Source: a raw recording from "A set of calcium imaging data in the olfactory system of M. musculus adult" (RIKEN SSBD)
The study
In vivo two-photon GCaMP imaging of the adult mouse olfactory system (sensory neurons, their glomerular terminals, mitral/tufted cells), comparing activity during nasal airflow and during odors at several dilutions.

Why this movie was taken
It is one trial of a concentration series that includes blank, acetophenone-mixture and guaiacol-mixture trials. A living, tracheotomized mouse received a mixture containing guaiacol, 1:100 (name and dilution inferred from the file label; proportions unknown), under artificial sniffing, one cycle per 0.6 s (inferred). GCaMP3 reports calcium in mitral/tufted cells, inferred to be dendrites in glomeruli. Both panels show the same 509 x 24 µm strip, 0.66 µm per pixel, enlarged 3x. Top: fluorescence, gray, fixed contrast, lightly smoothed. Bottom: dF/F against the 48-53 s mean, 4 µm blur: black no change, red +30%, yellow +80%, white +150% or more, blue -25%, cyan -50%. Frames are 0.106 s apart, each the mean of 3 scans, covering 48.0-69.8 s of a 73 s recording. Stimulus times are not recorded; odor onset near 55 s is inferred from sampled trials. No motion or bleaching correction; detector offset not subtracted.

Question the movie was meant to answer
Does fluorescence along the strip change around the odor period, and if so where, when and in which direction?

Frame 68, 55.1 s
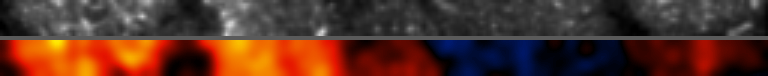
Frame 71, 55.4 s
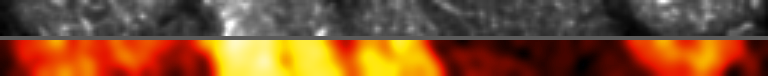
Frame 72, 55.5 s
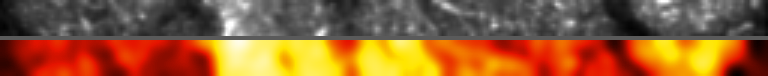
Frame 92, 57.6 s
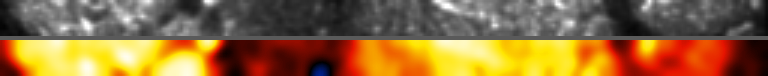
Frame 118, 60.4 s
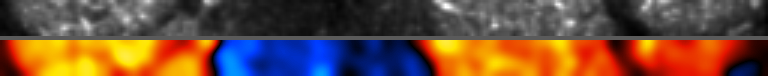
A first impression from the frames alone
One glomerular unit flips from the strongest early excitation to deep, pulse-free suppression that outlasts the odor. Seen: mitral/tufted calcium jumps to about +45% at 55.1 s, reaches about +100% by 55.5 s, slides down without sniff pulses from about 56 s, crosses baseline near 58 s, and stays near -28% to the end with sharp borders. It does not lift at the probable valve closing near 61 s. The notes report that a blank trial lacks this and that the mixture at 1:900 keeps the unit excited for most of the odor. Inference: the pulses vanish while calcium is still high, which suggests the phasic receptor drive fails before the dendrites fall silent. That fits depolarization block or antagonism of the sensory axons somewhat better than inhibition arriving onto intact input, but calcium in the output dendrites cannot decide.

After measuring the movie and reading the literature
Strong odor turns one smell unit off
In one trial in one mouse, a unit of the brain's smell centre answered a strong odor at once, lost its sniff-by-sniff pulses, then went dark to the end of the clip, whereas at three weaker doses it kept pulsing or recovered after the odor ended.

Each glomerulus gathers axons from sensory neurons carrying one receptor and passes their signal to mitral and tufted cells. Here each artificial sniff makes the dendrites pulse at 0.6 s even without odor. Does one unit really flip from excitation to silence at the strongest guaiacol mixture?

It does, in the single 1:100 trial: 2 of 6 units, B and its neighbour C. No repeat at this dose exists, and the input was not imaged, so cause is untested. B peaks near 55.7 s, is half down by 57.0 s, crosses baseline near 58 s and sits at a flat -58% (display floor removed) to the end of the clip. On the way down it has almost no pulses; injected pulses of the usual depth are recovered there, so they would have been seen. Neighbours pulse strongly in the same frames. Registration, saturation and three-scan averaging do not explain it. B began with a raised baseline, so part of the depth is loss of extra activity.

The other doses give context. B's excitation shortens with dose in 4 of 4 odor trials, from 6.3 s to 2.0 s between onset and half-fall, though odor name changes too. At 1:900, in 2 of 2 trials, B slides to near baseline with almost no pulses, then recovers to strong pulsing after the odor. At 1:100 it does not return within the clip. The blank shows none of this. This suits sensory neurons driven out of their working range and recovering as odor clears.

Several measurements limit that reading. The first reader argued that pulses vanish while calcium is high, pointing to failed input. That order holds in 1 of 2 shut-offs: C keeps pulsing as it falls, and so does B at 1:900. At the very peak a signal ceiling could hide pulses. Unit E loses pulses without being excited first, in two trials. At 1:900, B's rebound coincides with the other units returning to baseline, as release from inhibition would give; against that, after odor at 1:100 the others are less active than at acetophenone 1:900 during odor, yet B is far more suppressed. I put overdriven input at about 60% and inhibition at about 22%.

The phenomenon is known. PMC11633753 reports the same switch, fall below baseline and delayed rebound in mouse mitral/tufted glomeruli and in sensory axon terminals, with a depolarization-block model. PMC8059884 reports loss of inhalation coupling in glutamate input at higher concentration. The probable source paper could not be read. What is left as new is a sniff-resolved detail in one unit of one trial. Sensory-axon imaging, repeats and a longer recording would decide.

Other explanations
1. Bulb inhibition (lateral or feedforward), about 22%. For: at 1:900 B's rebound coincides with the fall of the other units' summed signal to baseline (Gua 1.08 to 0.57, Acp 0.89 to 0.57), as release from inhibition would give; E is suppressed at Acp 1:8100; modelled non-monotonic glomeruli need interglomerular inhibition. Against: after odor at 1:100 the others sum to only 0.71-0.80 with B at -58%, whereas at Acp 1:900 they sum to 0.89 with B at +185%. B's floor does not lift as others decline (r = +0.47, but over a tiny range). Only units in this strip are counted. Glutamate imaging found suppression mostly matched by loss of input.
2. Receptor antagonism or inhibition by a mixture component, about 10%. For: mixtures; antagonism is widespread in sensory axons. Against: strong excitation by the same mixture first, and similar B responses to both 1:900 mixtures.
3. Block in mitral/tufted cells, terminal depletion, or plain transduction adaptation, about 6%. Dendritic block should hold calcium high; adaptation alone does not easily silence baseline airflow pulses.
4. Artefact, under 2%. Neighbours behave differently in the same frames and structure stays registered.

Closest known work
Nearest: PMC11633753 (opened; Sci Adv 2024). Same: mouse mitral/tufted GCaMP glomeruli; the most sensitive glomerulus turns to rapid adaptation at high concentration, falls below baseline and rebounds after a strength-dependent delay; also seen in sensory axon terminals; modelled as depolarization block. Differs: single odors; in the passages read I saw no sniff-by-sniff pulse analysis. Left as new: only the sniff-resolved detail, in one trial.
PMC8059884 (opened): glutamate onto mitral/tufted dendrites at 2 Hz inhalation adapts more and loses inhalation coupling at higher concentration. Differs: glutamate sensor; lasting off-state not seen in the passages read.
PMC11908152 (opened): non-monotonic mitral/tufted glomeruli, mostly sensitive ones, inhibition model; smaller responses rather than rapid adaptation.
PMC7335155 (opened): antagonism in sensory axons for mixtures.
PMC4672005 (opened): concentration and adaptation in mitral/tufted spikes; cites Lecoq 2009 for strong peripheral adaptation.
PMC6666444 (Lecoq 2009): not in the open collection, not read. Tadres 2022 (fly): seen only as a citation.

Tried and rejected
General 'rhythm fails before calcium' order: rejected after measuring 7 declines; only B at 1:100 shows it. 'Pulse loss proves block': rejected (E in two trials; C after Gua 1:900 is raised but pulse-free at 63-65 s). Motion or z-shift: <=0.5 px. Duplicate frames: none. Indicator or display ceiling: possible at the peak, not during the fall. Averaging of 3 scans lowers 0.6 s pulses by only 5% and affects all units alike; the strip average holds in all four subregions of B. The excerpt ends at 69.8 s, so 'outlasts' is a lower bound and recovery is unknown. Valve change: blank shows brief A1 transients and mild B/C rises, no shut-off. Carry-over odor behind B's raised baseline: not testable, trial order unknown.

